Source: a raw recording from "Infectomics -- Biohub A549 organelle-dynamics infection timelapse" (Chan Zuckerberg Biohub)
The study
The archive holds timelapses of live A549 human lung adenocarcinoma cells carrying fluorescent reporters, filmed on a combined label-free and light-sheet microscope. With this marker there are 6 fields labelled uninfected and 30 labelled dengue virus, MOI 5.

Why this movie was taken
It is one field of a collection made to follow organelles with and without infection; it was not chosen for what it shows and may be uneventful. The archive labels well D2 as dengue virus, MOI 5, but this is doubtful: the well may be an uninfected control. Left panel: fluorescence, green = SEC61B (endoplasmic reticulum), magenta = pAL40 (viral infection reporter); overlap looks white. From general knowledge, not the record, such sensors are anchored in the endoplasmic reticulum and move into the nucleus when cut by the viral protease. Right panel: label-free phase of the same field, one plane. 67 frames, 30 min apart, from 3 h to 36 h after infection if the archive's time is that of the first frame; 0.227 µm per pixel. Fluorescence is a projection that may miss part of the cells' depth; gamma is 0.7, contrast is fixed and bright parts can saturate. Bleaching, drift and focus are uncorrected.

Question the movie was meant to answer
Do the endoplasmic reticulum, the reporter's brightness or location, and the cells' shape and number change over time, and if so, when and in which cells?

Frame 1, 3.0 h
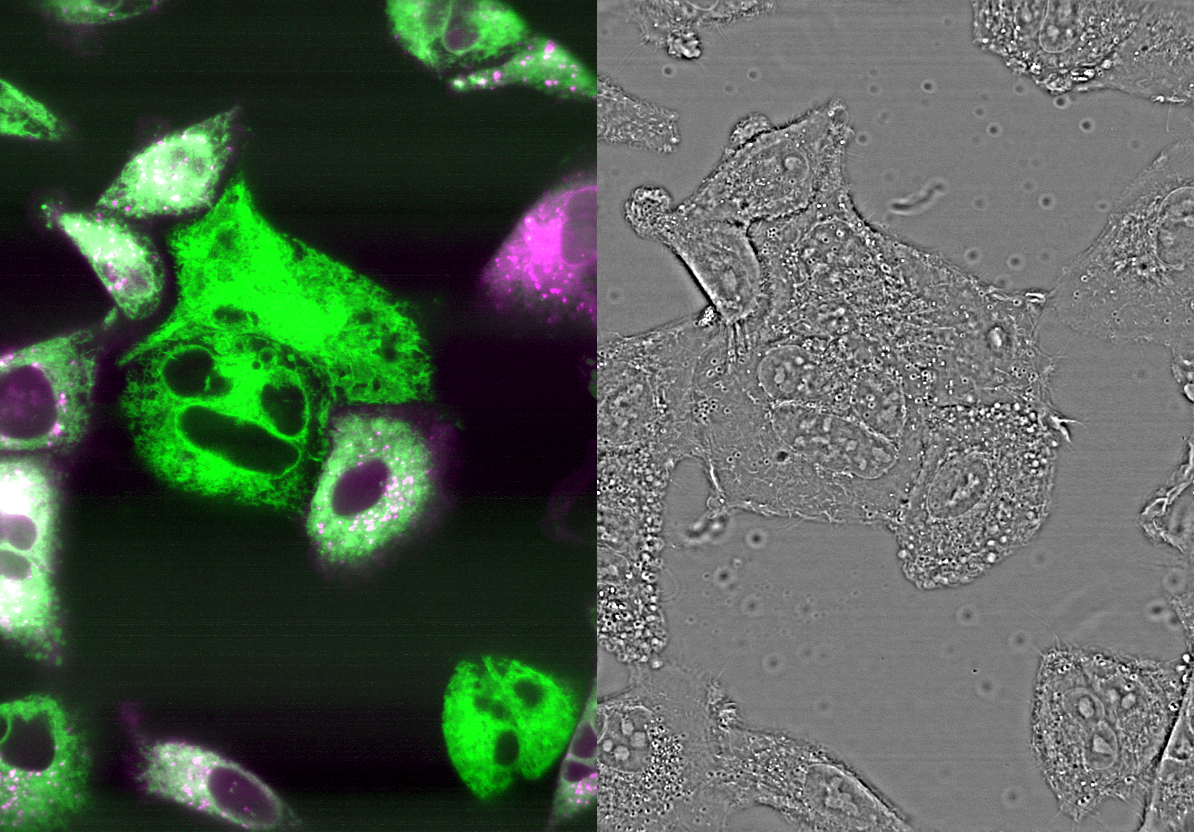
These are A549 lung epithelial cells spread on a substrate. SEC61B, a subunit of the translocon that feeds new proteins into the ER, marks an organelle continuous with the nuclear envelope. Dengue translates its polyprotein on this membrane and remodels it into replication sites, so the movie asks whether the ER reorganises and whether viral protease releases pAL40 into the nucleus. Whether this well received virus is uncertain.

At 3 h, the ER looks intact in most cells: it is dense around nuclei, opens into a fine tubular mesh toward the cell margins, and outlines the envelopes of the large central cell, which has three nuclear profiles and is probably multinucleate. Expression is uneven. That cell and its neighbour carry intense SEC61B with almost no visible pAL40, so they could hardly report infection, while a cell at the field's edge shows mainly pAL40. Most reporter-positive cells hold pAL40 in the cytoplasm, with bright puncta that may be lysosomes or aggregates. Their nuclei are dimmer, with only a faint signal that could be basal reporter or out-of-focus light, so there is no clear sign of cleavage, as expected this early. Two small, compact cells beside the central pair bear blebs in phase, possibly from stress or incomplete spreading.

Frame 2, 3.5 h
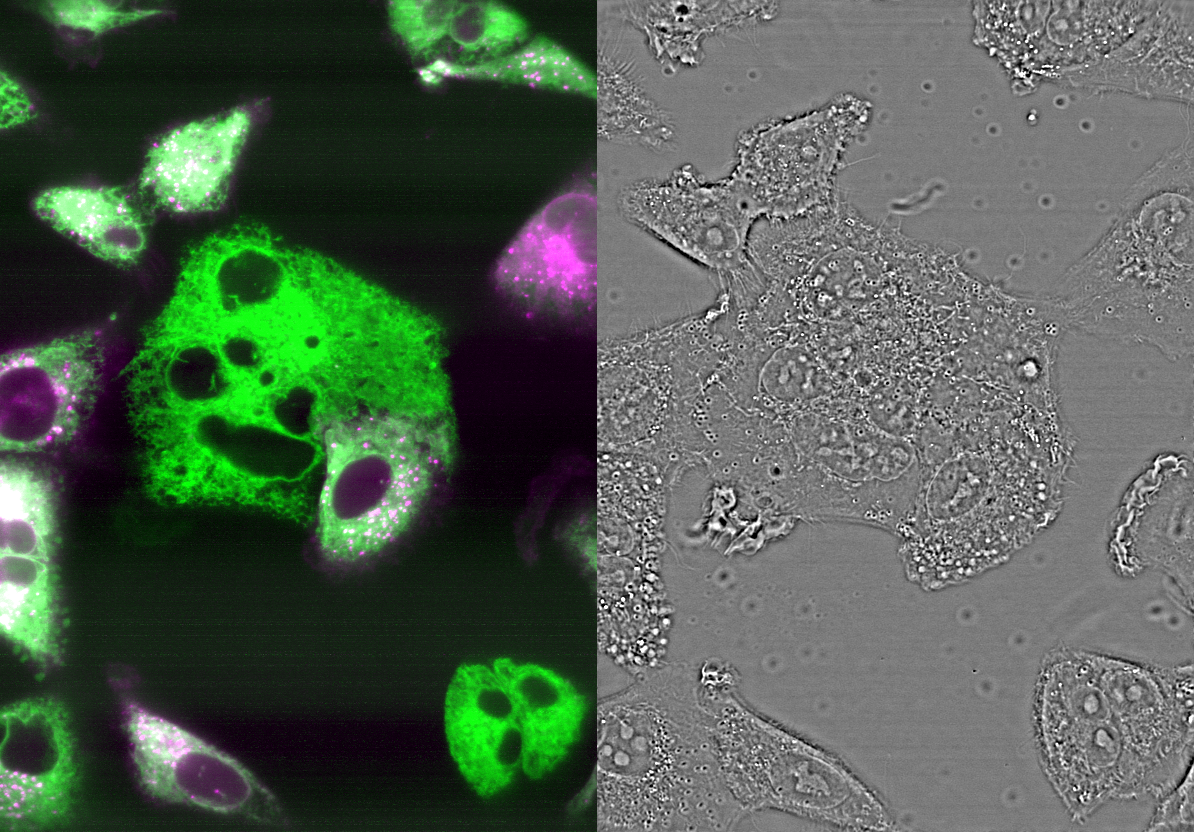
The ER of the two strongly SEC61B-positive central cells now forms a single field, so they may have fused, or may already have shared cytoplasm. At 3 h a thin ER-poor cleft holding small ER-rimmed vesicles curved around the multinucleate cell; now one uninterrupted ER network surrounds its three nuclei and the nucleus of the upper cell, which has become sharply outlined, along with smaller ER-free spaces that could be vacuoles or micronuclei. Phase showed no evident cell edge along the cleft at 3 h, although it did show the border with the punctate neighbour, so closure of a seam between two ER domains of one cell is as possible as a fresh fusion. Overlapping flat cells could also look like this in projection. Nothing here ties the change to dengue. The adjoining pAL40-positive cell presses closer, but its puncta stay on its own side, so it appears separate.

The two small cells have shed most of their blebs and shifted away from the central pair, favouring recovery or spreading over death. Ruffles at other cell margins show active motility. pAL40 remains cytoplasmic and punctate, with nuclei still dimmer: no sign of cleavage.

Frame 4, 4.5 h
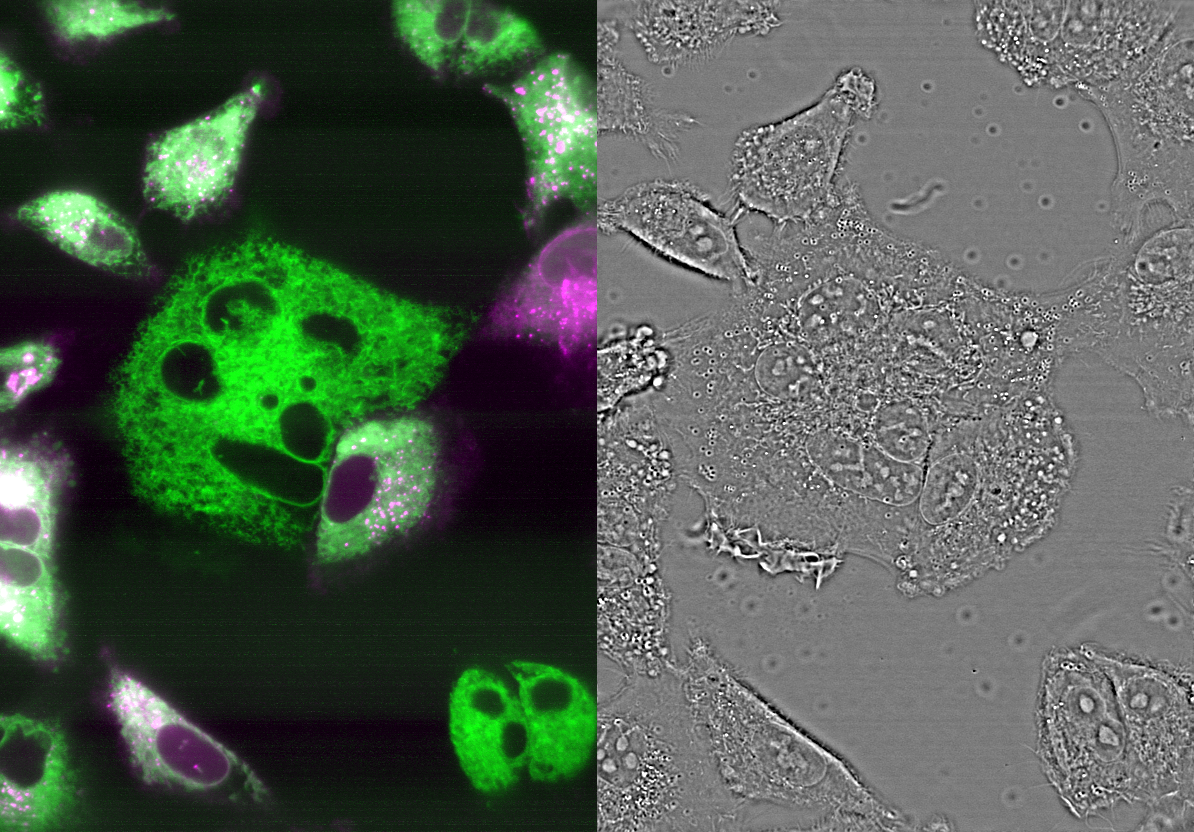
The central cell is flattening and still behaves as one multinucleate unit. Its dense ER core opens into a looser network, and a further nucleus emerges to the right of that core, bringing the count to about five, most with nucleoli in phase. No cleft has reappeared, which strengthens the case for a single syncytium, although tight overlap is not excluded. Two of the small ER-free pockets persist, still unidentified. Bright SEC61B lines in several nuclei are probably envelope folds.

The syncytium tapers toward the pAL40-rich cell at the field's edge until the two touch, yet neither marker visibly crosses. The adjoining punctate cell withdraws from its overlap and keeps a sharp border.

At the left edge a cell has probably entered mitosis. At 4.0 h an ER fold crosses its large nucleus, which looks evenly granular with no clear nucleoli in phase, as condensing chromatin would; by 4.5 h the visible part is a small, refractile, ruffled body with clustered pAL40 puncta and no nuclear outline. Retraction out of the field or death would also fit a contraction this fast. Elsewhere one cell at the upper edge crawls in behind a leading protrusion. Nuclear pAL40 has not clearly risen in any cell, so there is still no sign of cleavage.

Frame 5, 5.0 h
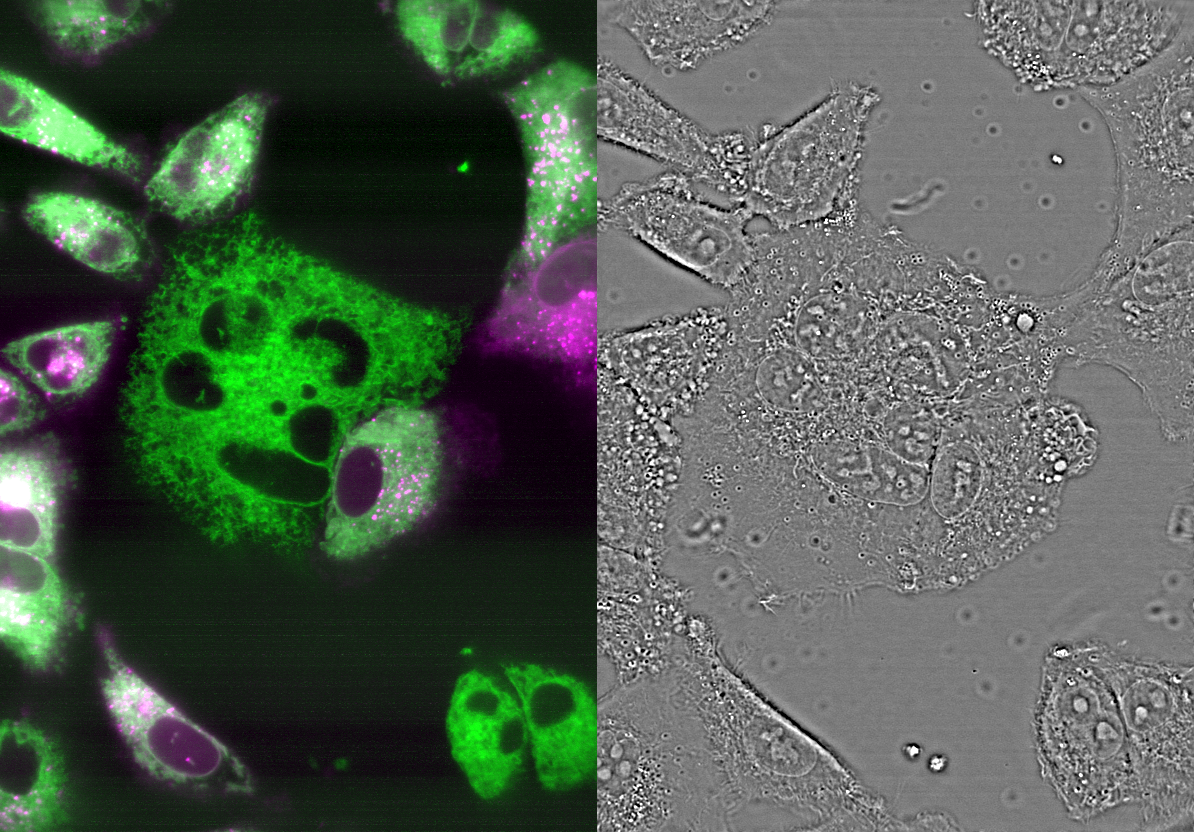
The cell that contracted at the field's left edge has most likely divided. A spread, triangular cell now occupies its place, with an intact ER rim around its nucleus, and a second cell with its own ER-rimmed nucleus lies beside it. Nuclear folding at 4.0 h, contraction at 4.5 h and two nucleated cells at 5.0 h form the order expected of mitosis, and a dying cell would not respread. Chromosome separation was not seen, and the second cell could have crawled in. The triangular cell's strong pAL40 signal is a clump of puncta that appears to indent or overlie the nucleus, unlike the even nuclear fill expected from cleaved reporter.

The syncytium keeps spreading. Its upper margin now shows separate ER tubules joined in polygons, as expected where the cytoplasm thins, and its lower ruffles have settled into a smooth lamella. The upper right nucleus opens into a larger crescent, probably because ER over or within a fold hides part of it. Both small ER-free pockets persist.

Nearby, one cell crawls in from the edge, while the punctate neighbour's outer margin gathers into a blebbed bulge, suggesting local contraction. Nuclear pAL40 has not clearly risen anywhere.

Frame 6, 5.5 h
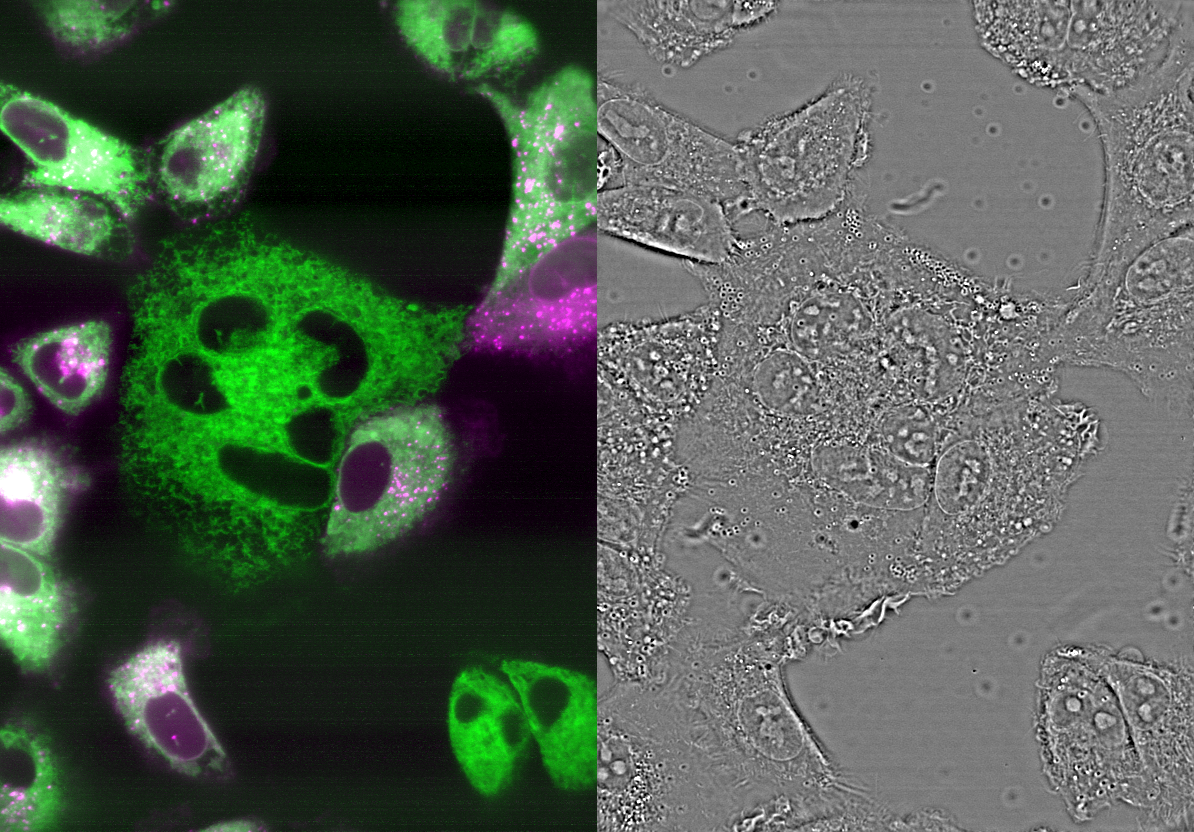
The syncytium is still spreading and rearranging its ER. Peripheral tubules reach further into the lower lamella, where ruffling has resumed, so last interval's smooth edge was only a pause. ER has also cleared from over the upper left nucleus, exposing more of its outline. This supports the idea that overlying or infolded ER, rather than nuclear shape alone, produces some of these partial profiles. One of the two small ER-free pockets has vanished. A vacuole that collapsed or merged, or ER sliding over the pocket, would explain that more easily than loss of a micronucleus, though the survivor remains unidentified.

The punctate neighbour has resorbed its blebbed bulge into a flatter, ruffled margin, so that contraction was transient. Below the syncytium, the spindle-shaped cell has pulled in its long tail, and at the upper left a bright cell crawls into the field until it abuts its neighbour.

Nuclear pAL40 has not clearly risen, and the triangular cell's clump still sits against its nucleus: no sign of cleavage.

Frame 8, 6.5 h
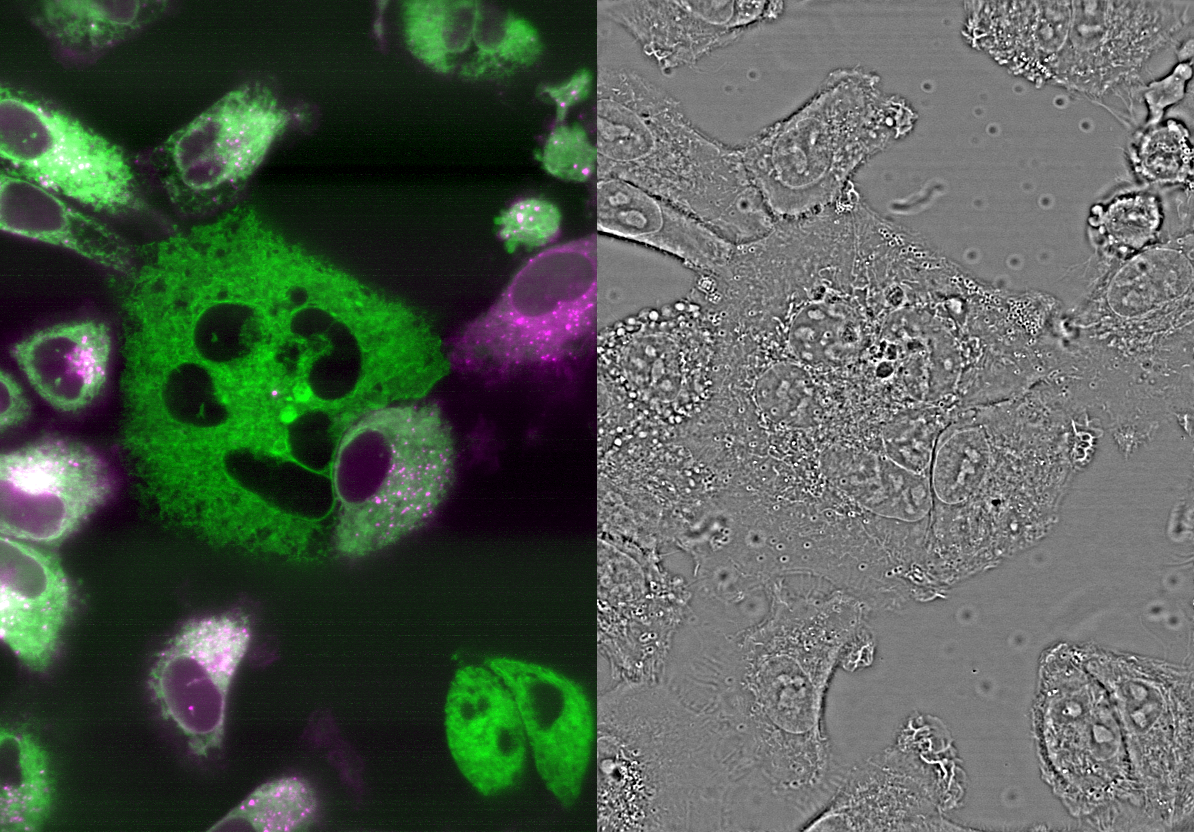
The pAL40-positive cell at the upper right edge has rounded and probably divided. At 6.0 h it was still attached but narrowing, with a rounder nucleus whose outline was blurring. By 6.5 h its place holds two rounded, refractile, blebbed bodies of similar size, each with a dense bar in phase that could be chromatin, beside a shrunken protrusion above; all carry SEC61B and pAL40 puncta and neither body shows a nuclear outline. Late mitosis, with blebbing as the cells separate, explains a matched pair within 30 min better than apoptotic fragmentation, but chromosome separation was not caught and early death is not excluded. Its nucleus showed no pAL40 fill beforehand, so nothing ties the event to dengue.

In the syncytium, ER spreads more evenly as the central core fades, while the lower margin draws back slightly. Bright SEC61B globules appear among the nuclei, one by 6.0 h and then two, beside new ER-poor pockets matching dark vesicles in phase. Stacked ER, autophagy or vacuolation could explain them. They are not proof of viral remodelling. One pAL40 punctum sits there too, perhaps in a lysosome.

No nucleus elsewhere shows a convincing pAL40 rise.

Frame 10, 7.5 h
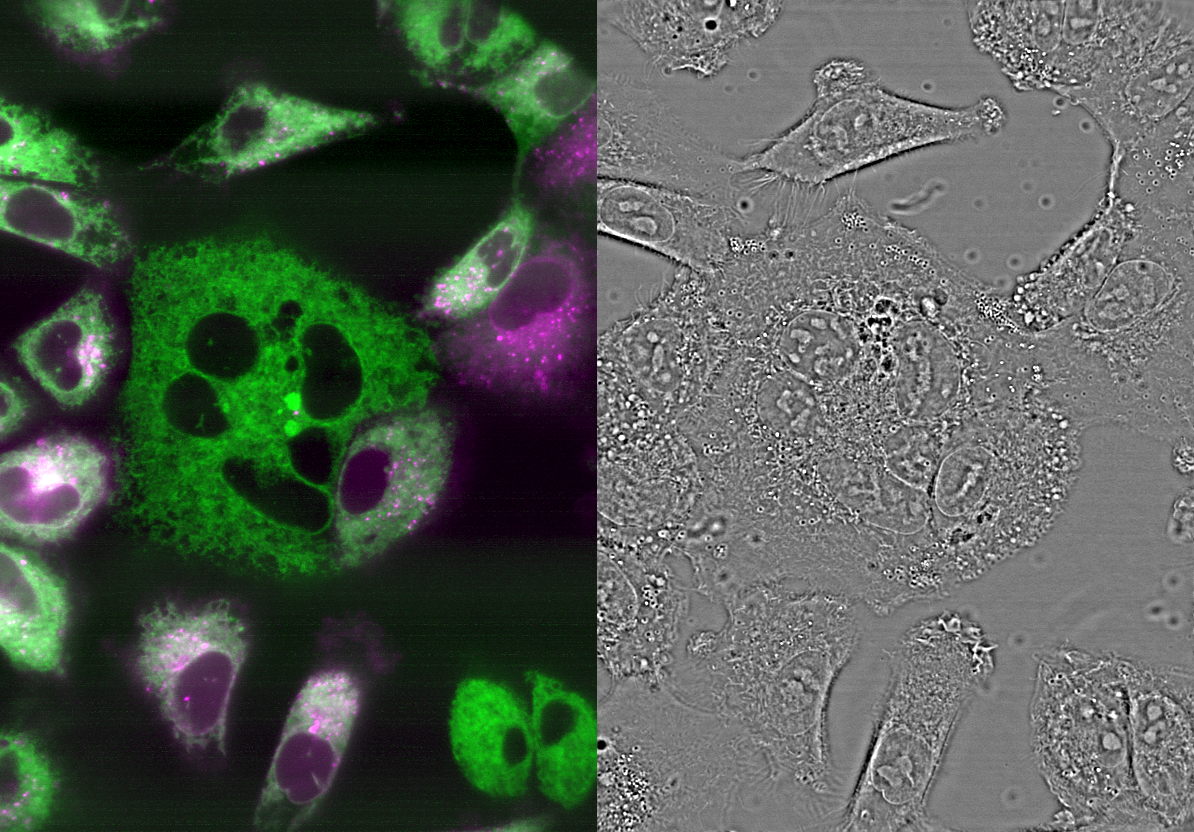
The pAL40-positive pair at the upper right edge is respreading as two daughters, which makes division far likelier than fragmentation. By 7.0 h the two rounded bodies have spread into cells joined by a thin strand, and by 7.5 h each has a single nucleus outlined by SEC61B. Dying fragments would not respread or show intact nuclei. The strand could be a stretched cytokinetic bridge, and the blebbing fits mitotic exit, although chromosome separation was not seen. Both daughters keep pAL40 mostly outside the nucleus.

In the syncytium, ER has cleared from the upper right nucleus, revealing a full oval, so its crescent was largely overlap. The ER-poor pockets regroup between the nuclei, matching dark vesicles in phase, which favours dynamic vacuoles. Both SEC61B globules persist, and the peripheral ER mesh loosens.

The cell above the syncytium pulls away, leaving retraction fibres, while a spindle-shaped cell crawls in below behind a ruffling front. No nucleus shows a convincing pAL40 rise.

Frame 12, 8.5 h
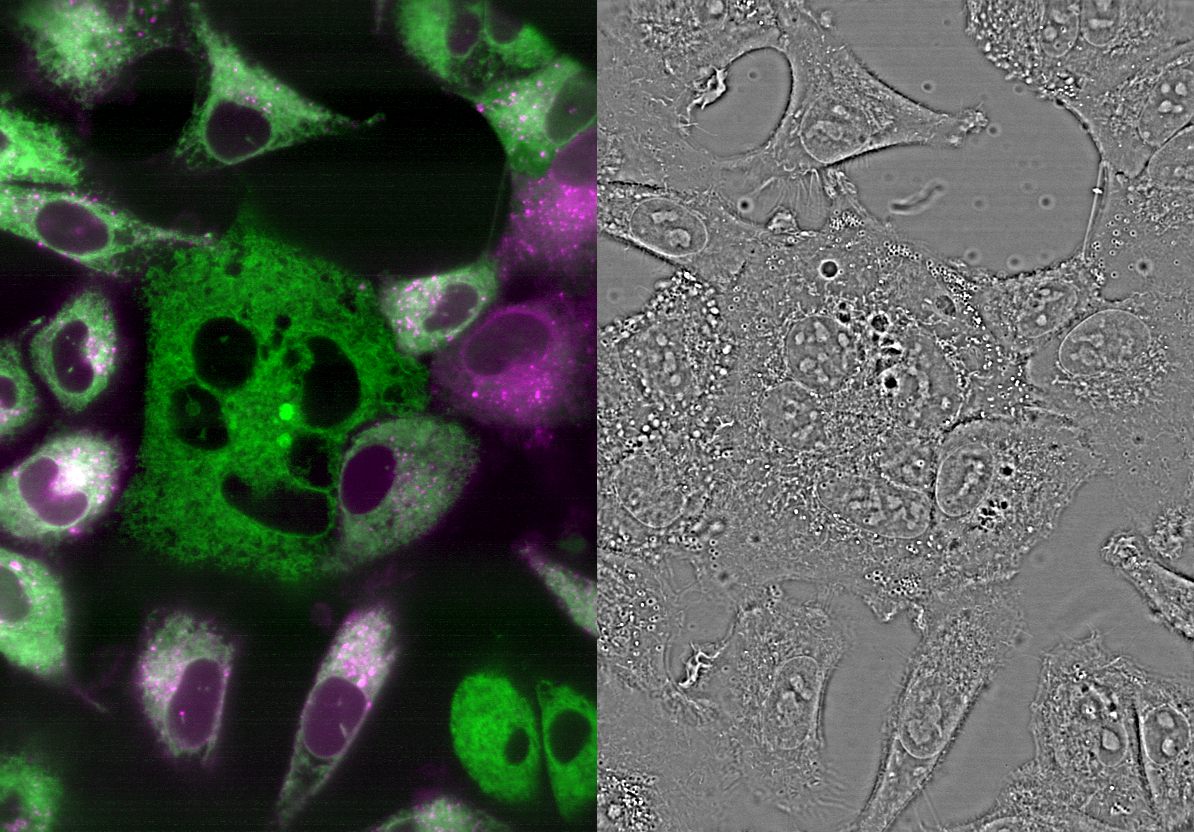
The two presumed daughters at the upper right are still moving apart and finishing their return to interphase shape. Their connecting strand has become a fine thread with a small bead, which could be a midbody, so this supports division, although abscission is not seen. The lower daughter first flattens against the syncytium, then rounds out, its nucleus changing from a narrow profile to an oval enclosed by ER.

The syncytium pushes a pointed protrusion, carrying ER, toward the cell above, to which fine fibres still join it. That cell has swung its body around and extended upward, meeting another cell's lamella around a bare gap. A new ER-free hole in the syncytium's upper lamella matches a round vesicle in phase, again favouring vacuoles. Both SEC61B globules persist.

Below, the spindle-shaped cell replaces its ruffled front with a smoother lamella reaching the syncytium. Even, low pAL40 in several nuclei shows no convincing rise, so cleavage remains unsupported.

